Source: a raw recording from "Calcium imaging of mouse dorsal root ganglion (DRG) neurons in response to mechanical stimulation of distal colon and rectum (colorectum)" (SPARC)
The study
The authors record sensory neurons in ganglia still connected to the colorectum ex vivo, to test their sensitivity to mechanical and chemical stimuli and map where colorectal neurons lie.

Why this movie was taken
It is one of many routine recordings, not chosen for its content, and may be uneventful. It shows an L6 DRG of mouse 20200826 (zymosan group; sex and age not given). VGLUT2 sensory neurons express GCaMP6f (brighter when calcium rises); widefield. The stimulus, read from the file name, is probably graded colorectal distension (15 to 60 mmHg); onset times are not recorded. Only a small share of the neurons serve the colon. Left: fluorescence, reduced in size. Right: same field, aligned, each spot's rise over baseline relative to its surroundings (black none, white 15%), lightly smoothed; it hides field-wide changes, and focus shifts, movement or debris can light it up. Rings or crescents during shifts are probably dust. 175 frames, one kept in 7 of 1225, so brief events can be missed. No time stamps (complete recordings in this series last about 30 to 35 s); scale unknown.

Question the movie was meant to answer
Do any neurons in this ganglion change calcium during the recording, and if so which, when and for how long?

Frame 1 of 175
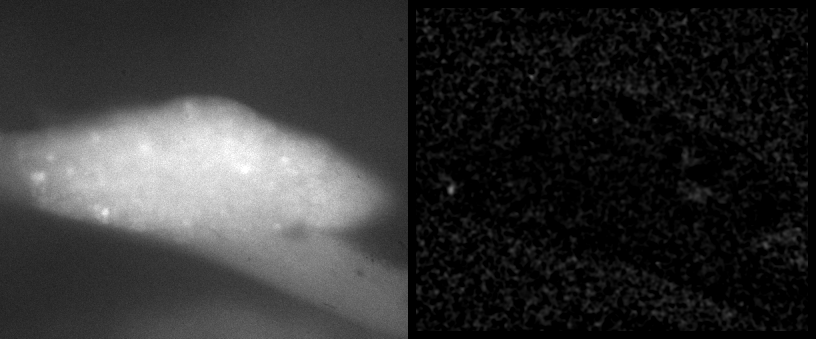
This L6 ganglion is at rest or close to it, with its VGLUT2 sensory neurons holding mostly steady calcium. The spindle-shaped swelling packs their cell bodies together, and the paler band running along and beyond one flank is probably a root or nerve carrying their axons. Each neuron sends one branch to a peripheral target and another to the spinal cord. In colorectal afferents, stretch of the gut wall opens mechanically gated channels in the endings. If spikes reach the soma, voltage-gated calcium channels open and GCaMP6f brightens, then fades over about a second or more as calcium is cleared.

Distension, probably graded, should therefore pick out the few colon-innervating cells and show their thresholds; zymosan, an inflammatory agent, may have sensitised them.

GCaMP6f glows diffusely across the ganglion, blurred by out-of-focus cells, with a few brighter somata, several clustered at the tapered end away from the emerging trunk. Steady brightness may mean more indicator, higher resting calcium or a shallower position, not firing. The rise map is nearly empty: one small spot beside that cluster could be a slightly active neuron or a slight shift, and the faint patches toward the opposite end are too diffuse to assign to cells. No response is established yet.

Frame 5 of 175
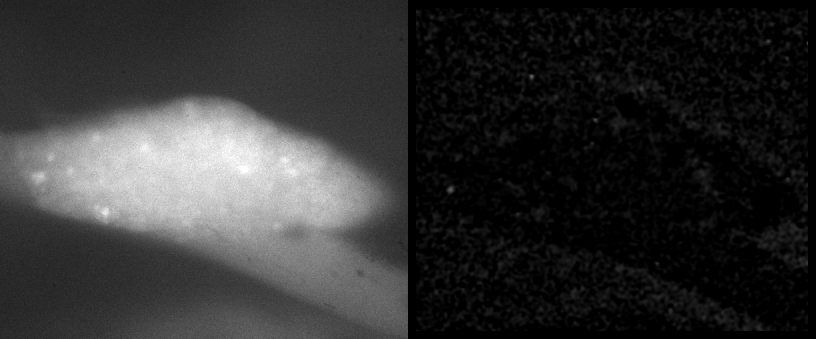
The ganglion still shows no convincing calcium response. If the usual recording length applies, this interval covers just under a second, long enough for a strongly driven neuron to brighten clearly with GCaMP6f, yet no soma climbs progressively above its surroundings.

One cell needs caution. Toward the end nearer the emerging trunk, a second small soma beside an already bright one becomes distinct after the first frame and stays visible. The rise map does not light up there; it was instead dark at that spot in the first frame, with pale patches around it that then faded. That pattern fits the tissue settling into focus or position better than firing, although a small rise back to its usual calcium level cannot be excluded.

The spot beside the tapered-end cluster persists but is slightly weaker, with no new rise, which weakens the case for an active neuron there. The colon-innervating cells, if any lie in this focal plane, are either not yet being stretched or remain below threshold.

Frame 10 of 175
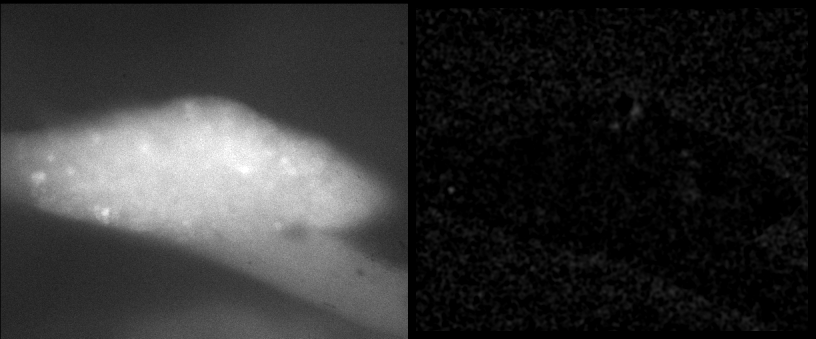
The ganglion's neurons show no established calcium response yet, but the colon has probably just received its first distension step. The whole ganglion moves sideways from about frame 8 and settles by about frame 11, by roughly half a soma's width. Slow drift is unlikely, because other distension recordings of this series jump at almost the same point, whereas a mucosal-flow recording shows no such step. In a closely similar preparation, pressure was raised in four 5 s steps from 15 to 60 mmHg (PMC6513768). No pressure trace confirms that here.

The weak crescent toward the trunk end forms around frames 8 to 9 and then breaks up, so it is probably movement. A small soft spot near the convex margin appears only at about frames 9 to 10. It could be the first neuron recruited or a focus effect, and it is too new to judge.

The clustered somata at the tapered end keep their brightness, and the small spot beside them weakens. No colon-innervating neuron is identifiable yet.

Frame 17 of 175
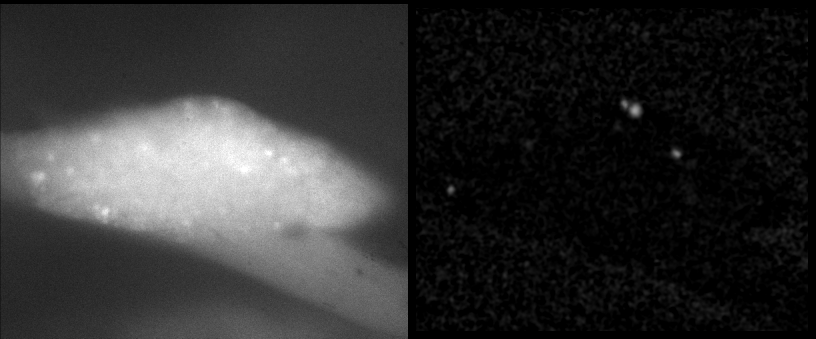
A few of the ganglion's neurons may now be raising their calcium, the first plausible responses so far. Near the convex margin, the soft spot from frame 10 becomes compact, strengthens through about frame 16 and holds at roughly 8 to 10% above baseline. A second, smaller soma right beside it, at the crest of the margin, joins by about frame 15. Toward the trunk end, another small soma climbs from about frames 10 to 11 and becomes distinct beside already bright cells.

If these are colon afferents, the rise and hold would fit sustained spiking, with calcium entering faster than it is cleared, and the staggered starts could reflect different stretch thresholds. The ganglion reached its new position by about frame 11 and stays there, yet the two marginal signals keep growing, and the crest soma starts only at 14. That favours firing over simple displacement, although a slow depth change could do the same; the tapered-end spot also strengthens a little. Most neurons show no local rise.

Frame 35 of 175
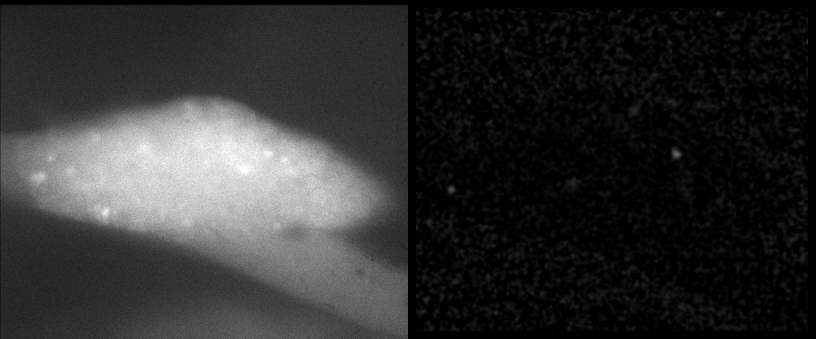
The strongest candidate neuron, the soft one near the convex margin, has probably finished a calcium transient. Its signal stays raised through about frame 29, weakens by 32 and is almost back to baseline at frame 35, while other somata stay sharp. The ganglion holds its displaced position throughout this fall, so the tissue returning to its starting place cannot explain it, though a small local depth change still could. At the usual recording length, the rise lasted about 4 s and the fall about 1 s, which would fit a sustained spike train that stopped, after which pumps and buffers cleared the calcium. Because the displacement persists, adaptation of the afferent is somewhat likelier than release of the stretch.

Its smaller neighbour at the crest peaks near frame 17, is faint at 20 and gone by about 24, as a brief response that adapts quickly would be.

The trunk-end soma remains raised, only slightly weaker. It may still be firing, but the tapered-end spot holds in much the same way, so a lasting offset from the shift is possible. Most neurons show no local rise.

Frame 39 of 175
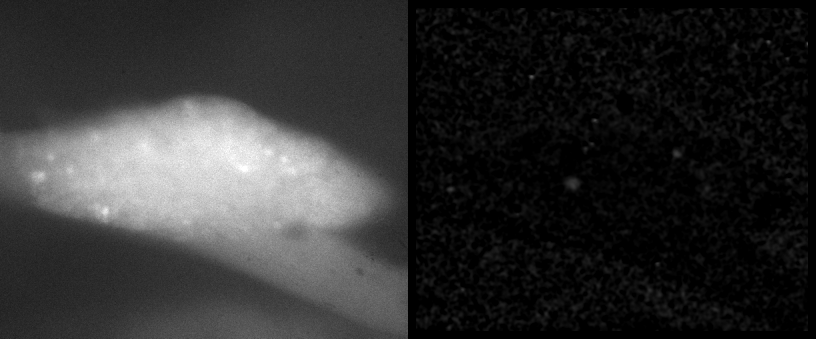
The first stretch has probably just been released: the ganglion springs back almost to its starting position at frames 36 to 37. The trunk-end soma stays raised until then and afterwards falls steadily, to about half by frame 39. The movement is over within about 0.4 s at the usual recording length, but the soma goes on dimming, as calcium clearance after the end of spiking would do. This supports firing in that cell. The tapered-end spot also weakens, but it had been declining since about frame 30, so it does not clearly follow the release.

A neuron in the middle of the ganglion may be starting a calcium rise. Its spot is weak at frame 35, builds through 37 and 38, and is the clearest local rise at 39. It is broad and soft-edged, with no distinct soma visible in the raw fluorescence, so a responding cell below the focal plane is plausible, though its growth during the shift leaves a change of depth possible.

An elongated patch near the trunk-end soma at frames 37 to 38 vanishes by 39 and is probably a movement effect. Most neurons show no local rise.

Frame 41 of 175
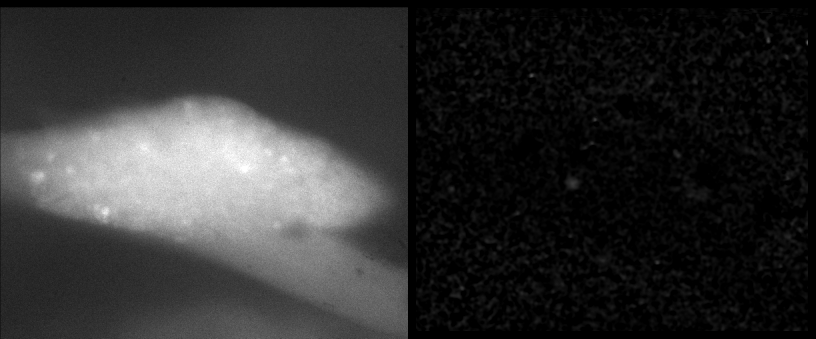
A second distension step probably begins at frame 41, when the ganglion jumps again from near its starting position, this time nearly twice as far as at the first shift. No neuron has answered yet. The trunk-end soma is still fading, about 1 s after the first displacement ended, which fits slow calcium clearance better than the movement itself, already complete. The tapered-end spot continues its own slow decline.

The mid-ganglion neuron probably still holds raised calcium, having stopped climbing. Its round spot keeps about the same strength through frames 39 to 41, perhaps slightly weaker at the end, and stays at the same place in the tissue through the jump, which argues against dust fixed in the optics. A plateau would fit continued spiking, with calcium entry roughly balancing clearance. A change in depth could still produce it, since no soma stands out there.

A new diffuse patch toward the trunk end appears only at frame 41, beside a dark area and with the jump, so it is more likely movement than a firing neuron.

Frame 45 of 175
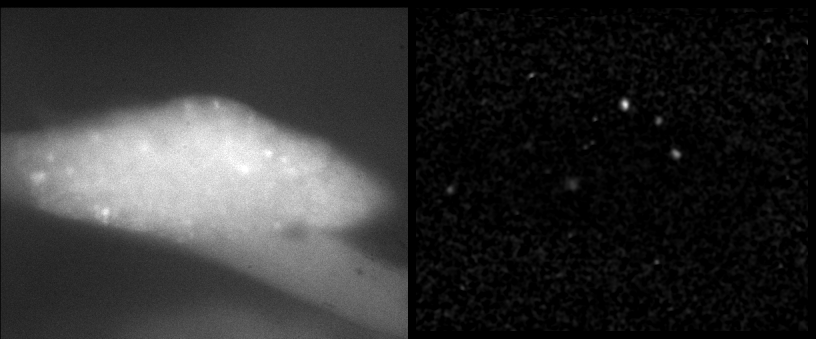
Several neurons brighten just after the ganglion's second, larger shift, probably because a second distension step is making them spike. The trunk-end soma rises first, clear by frame 42 and near its plateau by 45. The neuron at the crest of the convex margin follows: undetectable at 42, it is faint at 43 and the strongest signal in the ganglion by 45, with its soma now distinct in the fluorescence. This is the small cell that flickered beside the soft marginal neuron around frame 17. The soft neuron itself, the strongest during the first shift, is barely raised. A different small marginal neuron, further toward the trunk end and silent until now, appears at about 43 to 44.

Sub-second rises in sequence would suit colon afferents recruited at different stretch thresholds. The ganglion has held its new position since 41 while these signals climb, so displacement alone explains them poorly. The tapered-end spot strengthens as well, however, so some shared change of depth is not excluded.

The mid-ganglion neuron does not join this rise, staying weakly raised. The diffuse trunk-end patch disappears, as expected for movement.

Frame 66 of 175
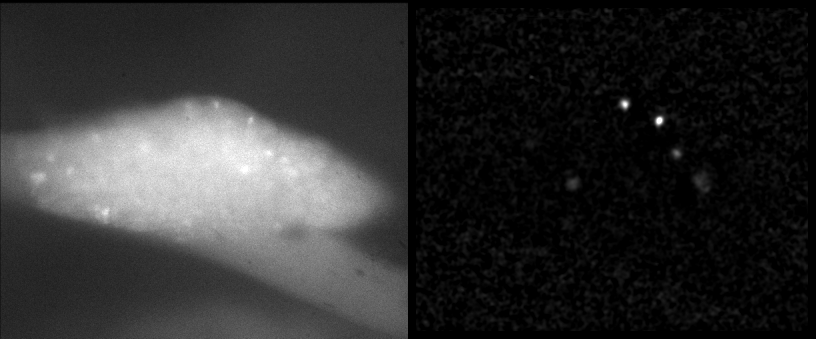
The small marginal neuron further toward the trunk end is probably firing in a sustained way. Its signal builds from weak at frame 45 to the map's 15% ceiling by about frame 59, nearly 3 s at the usual recording length, and holds through 66 while its soma becomes distinct in the fluorescence. The crest neuron plateaus by about 47 and weakens only slightly at the end. Calcium entry outpacing clearance during repeated spiking would produce both courses, the slower one perhaps reflecting a firing rate that builds.

The ganglion hardly moves between frames 45 and 65, and unrelated bright somata keep their sharpness, so neither displacement nor a general focus change explains these rises. The soft neuron beside the crest cell, prominent in the first episode, returns weakly, peaks near frame 50 and is gone by 59.

The tapered-end spot fades out by about frame 65 and the trunk-end soma slowly weakens. The mid-ganglion neuron stays weakly raised. At 66 the ganglion starts back toward its starting position, probably as the stretch is released, and the diffuse trunk-end patch that appears then beside a dark area is probably movement.

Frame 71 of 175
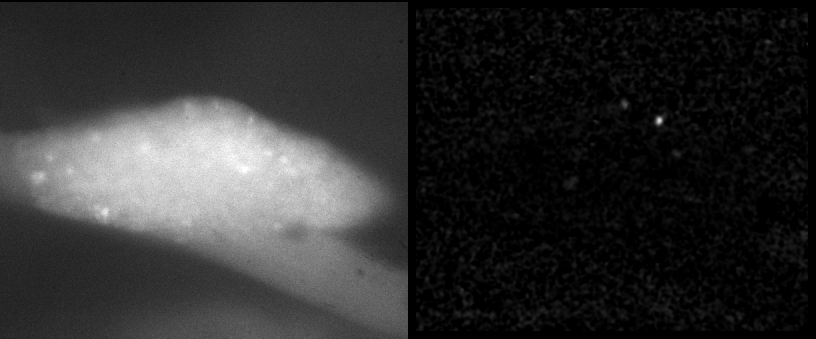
The candidate neurons are all losing their raised calcium signal, probably because the stretch has been released, spiking has stopped and calcium is being cleared. The ganglion returns most of the way to its starting position between frames 65 and 68, and the cells dim afterwards at their own pace. The crest neuron drops from strong to faint between about 67 and 71. The trunk-end and mid-ganglion cells fade toward background, and the smaller marginal neuron dims last, still well above baseline at 71. Its later fall may partly reflect the map's 15% ceiling.

The movement takes about 0.5 s at the usual recording length and the fading 1 s or more, compatible with GCaMP6f decay after firing stops. Signals caused directly by displacement, such as those at the nerve's edge and the diffuse trunk-end patch, vanish with the movement or soon after it. Unrelated bright somata, including those in the tapered-end cluster, keep about the same sharpness, so a shared focus change is unlikely to explain the joint fall. Cells that rose at different times but fall together fit colon afferents released from the same stretch.

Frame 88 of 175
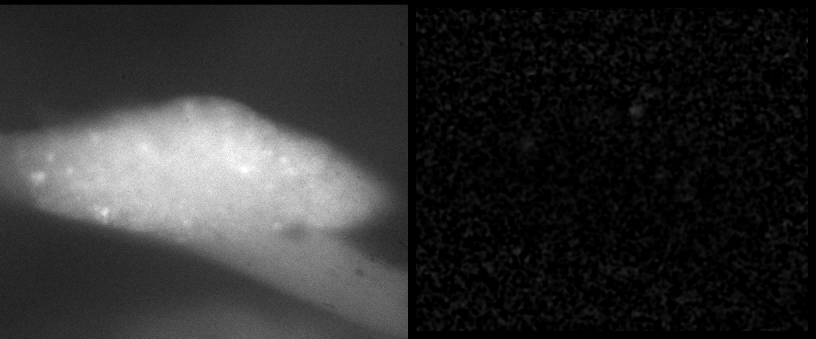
The smaller marginal neuron completes its return to baseline, probably because its spiking has stopped and calcium is being pumped out and buffered. Its rise shrinks steadily from frame 71, is faint by 79 and nearly gone by 82, about 2 s at the usual recording length, and its soma fades back into the ganglion's glow while the tapered-end somata stay bright. The ganglion lies still during this decline, so this is a good candidate for a true calcium response, perhaps of a colon afferent released from stretch.

The crest neuron has finished earlier: its rise is gone by about 74. Its place then looks dark in the rise map, as it did whenever this cell was at rest, and in the fluorescence it is no dimmer than at the start, so a true return to rest is the simplest reading. The mid-ganglion signal is gone by about 79.

By frame 85 no candidate remains clearly raised. A small shift of the ganglion begins there, and by 88 the soft neuron between the two marginal cells, the one that led the first episode, is faintly raised again. Weak firing at a further stretch, or movement, could cause this.

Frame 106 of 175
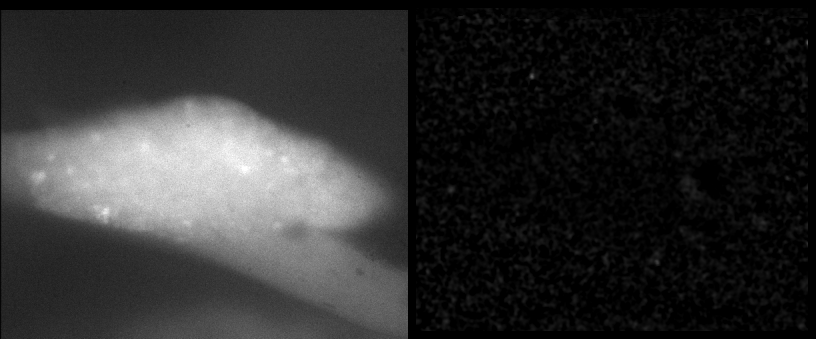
The earlier candidate neurons respond weakly once more, probably to a partial or late third stretch. The ganglion holds a small displacement, about that of the first episode, from around frames 85 to 97. The soft marginal neuron rises first, strongest near 90 and nearly gone by 94. The trunk-end soma and the crest neuron follow, faint at 93 to 94 and clearer by 97. After the ganglion moves back at about 98, the crest cell is nearly gone by 101 and the trunk-end soma fades more slowly, through about 105. The smaller marginal neuron hardly takes part.

At the usual recording length these rises last roughly 1 to 2 s, fast enough for brief firing. The order, soft cell before crest cell, repeats the first episode, when the displacement was similar, as graded recruitment would allow. Movement of the same size repeated would also do so, and the doubtful tapered-end spot rises too, so confidence is limited.

At 106 the ganglion jumps again and a diffuse patch beside a dark area appears toward the trunk end, again probably movement. Most neurons show no local rise.

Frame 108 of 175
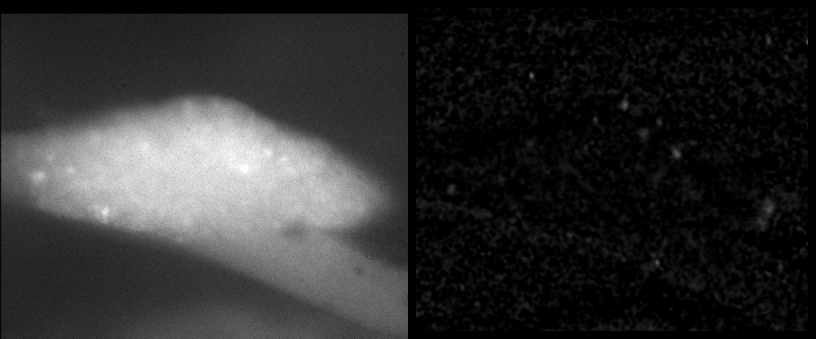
A new and stronger distension step has probably begun, and the same candidate neurons start to brighten with it. The ganglion jumps at frames 106 to 107, farther than at any earlier shift and well beyond its previous positions, so these cells are not simply being carried back to a place where they looked bright before. The trunk-end soma leads, faint at 106 and clear by 107, and compact spots at the crest of the convex margin and at the smaller marginal neuron follow at 108, all within about 0.4 s at the usual recording length. That order repeats the rise around frames 42 to 45, as colon afferents with different stretch thresholds could do.

Movement still has to be considered, because the shift is large and some bright somata soften slightly, as a depth change or tilt would produce. The dark patch at the crest in frame 106 is how that cell looks in the rise map at rest.

The diffuse trunk-end patch fades while an elongated one grows at the ganglion's tip, probably an effect of that movement. The marginal spots, only just visible, must persist before firing can be argued.

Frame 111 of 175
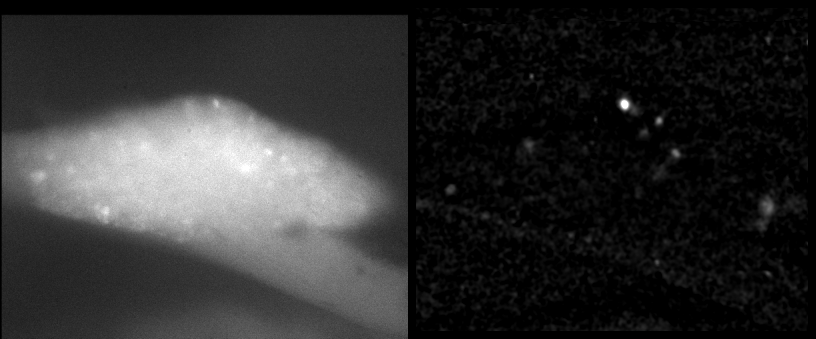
The neuron at the crest of the convex margin now gives the movie's most convincing calcium response, probably because a burst of spikes has opened voltage-gated calcium channels in its soma. It jumps from faint at frame 108 to near the map's 15% ceiling at 109 to 110, within about 0.4 s at the usual recording length, and holds there through 111 while its soma becomes distinct in the fluorescence. That speed suits GCaMP6f during firing. The bright somata elsewhere soften slightly rather than brighten, so a shared focus change cannot easily explain it, although local displacement remains possible after the ganglion's large jump.

If the cell serves the colon, distension has probably crossed its threshold again, and its larger rise than in the earlier episodes would fit a stronger stretch. The smaller marginal neuron strengthens more gradually, as it did before. The trunk-end soma approaches its own plateau. The tapered-end spot, a soft patch between the crest and the tapered end, and the tip patch rise as well, so some of the weaker signals may be movement.

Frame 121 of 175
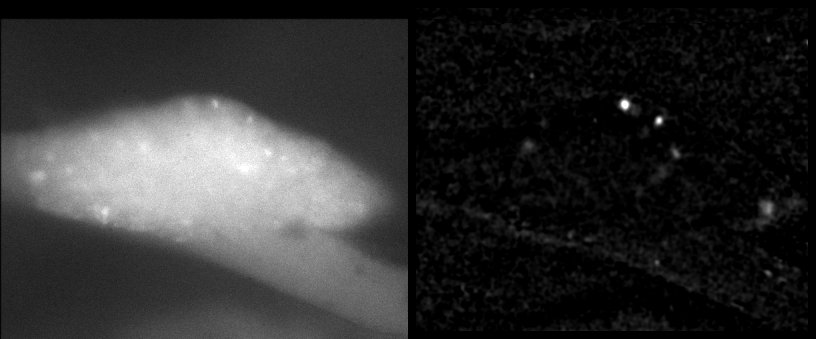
The crest neuron probably keeps firing, with calcium entry matching clearance, while the smaller marginal neuron is recruited more slowly. The crest soma stays at or near the map's 15% ceiling throughout, about 2 s at the usual recording length, so any further rise or slight decay would be hidden. The smaller neuron climbs steadily from frame 111, is strong by about 116 and close to the ceiling at 121, as its soma becomes distinct in the fluorescence.

This closely resembles frames 45 to 66: a fast crest cell, then a slower smaller one, with the soft neuron beside the crest cell rising weakly and fading again. Two colon afferents driven by repeated distension could give this sequence.

The ganglion keeps creeping farther from rest, a bright line grows along the nerve's edge, and many unrelated somata gradually lose sharpness. A general loss of focus should dim compact cells, so the two marginal neurons brighten in spite of it, though local movement may contribute. The tapered-end spot, lost by about 118, may simply go out of focus. The trunk-end soma and diffuse tip patch change little.

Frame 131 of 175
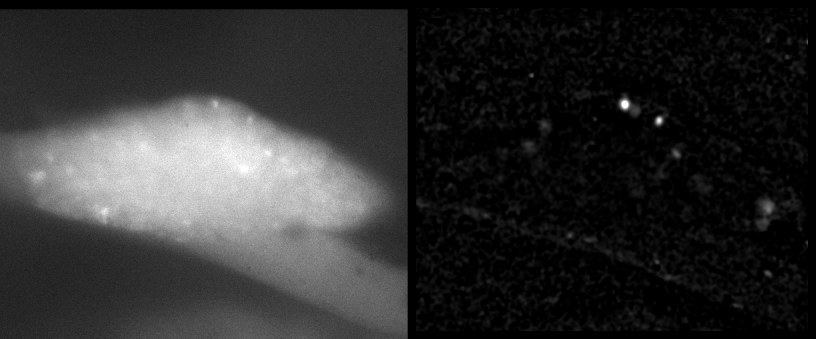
The crest neuron and the smaller marginal neuron still hold high calcium through what is probably the release of the stretch. Since about frame 109 the crest cell has stayed at or near the map's 15% ceiling, roughly 4 s at the usual recording length, and the smaller neuron weakens only slightly by 131, perhaps through mild adaptation.

The ganglion creeps to its farthest position by about frame 130, then falls back more than halfway by 131. The bright line along the nerve's edge begins to fade with it, and blurred somata start to sharpen, as movement effects should. The two marginal cells barely change, so neither position nor focus explains their signal well. Until the return, their plateau suits slowly adapting afferents held under stretch; just after it, calcium not yet cleared could keep them bright even if spiking has stopped.

The soft neuron beside the crest cell strengthens slightly, and another soft patch appears by 126 between the crest and the tapered end. These could be deeper, weakly active neurons or displaced glow. The tip patch splits into two lobes, more likely movement, and the trunk-end soma stays weakly raised.

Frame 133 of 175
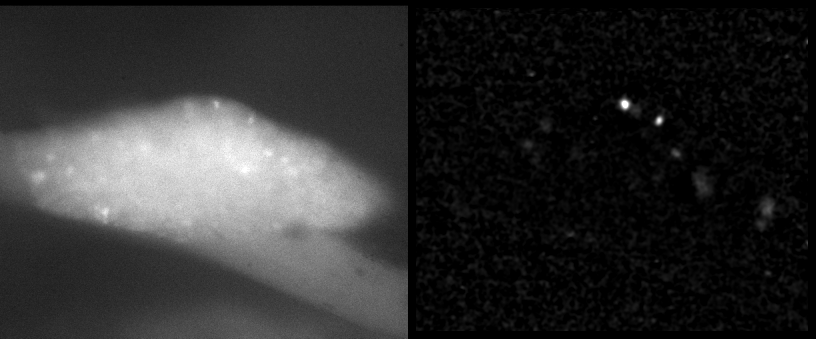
The crest neuron and the smaller marginal neuron keep their calcium high just after the probable release, either because they go on firing or because little has yet been cleared. Over about 0.4 s at the usual recording length, the crest soma stays at the map's 15% ceiling and the smaller neuron holds close to it, while the ganglion completes most of its return toward rest. The line along the nerve's edge almost vanishes, the tip patch and the weak patch toward the tapered end weaken, and unrelated somata regain sharpness, so these signals follow the tissue's movement much more than the two cells do. This supports a true calcium rise in both, although it cannot show whether spiking continues.

A diffuse patch between the trunk-end soma and the tip strengthens at frame 132 and then levels off. It is wider and more irregular than a soma, no distinct cell brightens there, and similar patches accompanied earlier shifts, so displaced glow is likelier than a newly recruited neuron. The trunk-end soma remains weakly raised, perhaps fading slightly.

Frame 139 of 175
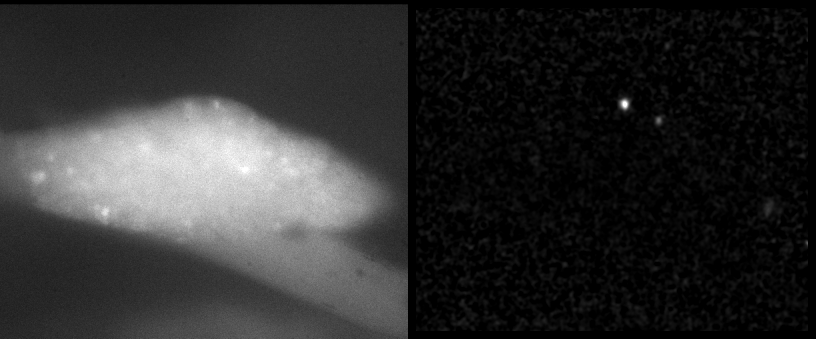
The smaller marginal neuron is probably ending its response, as its spiking slows or stops and calcium is pumped out and buffered, while the crest neuron stays strongly raised. The smaller cell falls steadily from near the map's ceiling to faint by frame 139, about 1.2 s at the usual recording length, and its soma sinks back into the ganglion's glow. The crest cell stays at or close to the ceiling, now for nearly 6 s, so most of any decline is hidden. The stretch has probably ended by about 131, so the crest cell's signal outlasts it, perhaps through afterdischarge or slower calcium clearance.

Movement competes poorly as an explanation for the smaller cell, because the ganglion is nearly still from frame 133 while it dims. The trunk-end soma fades over about the same time, as it did after the earlier returns, which suits calcium clearance in a second cell. The diffuse and tip patches also weaken and are more doubtful.

The order of fall of the two marginal cells is reversed from frames 67 to 82, which a simple repeat of the earlier movement would not predict.

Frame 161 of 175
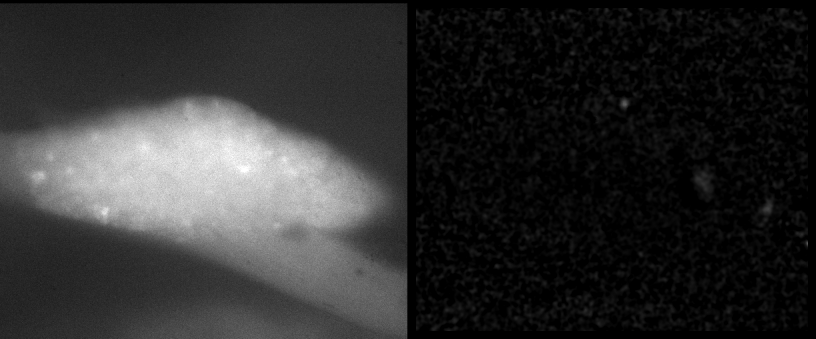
The crest neuron's calcium finally falls, probably because a slowing afterdischarge lets clearance overtake entry. Its signal leaves the map's ceiling by about frame 146, holds at a reduced level to 154, then weakens to faint at 161 as its soma dims in the fluorescence. At the usual recording length, this fall takes about 3.5 s and the whole response so far about 10 s. GCaMP6f usually fades faster once spiking stops, so the stepped, slow decline suggests that firing tapered off, or that this soma clears calcium slowly.

The ganglion had returned close to rest by about frame 135 and hardly moves in this interval, and unrelated somata keep much the same sharpness. A staged release of stretch or a focus change therefore has little support, and the response outlasts the probable distension by several seconds. Sensitisation by zymosan could promote such persistent firing, but nothing here tests that.

The smaller marginal neuron finishes first, nearly gone by 146. The diffuse patch toward the trunk end returns and slowly strengthens from about 150, but remains wider than a soma with no distinct cell beneath it, so displaced glow is likelier than firing. The tip patch lingers.

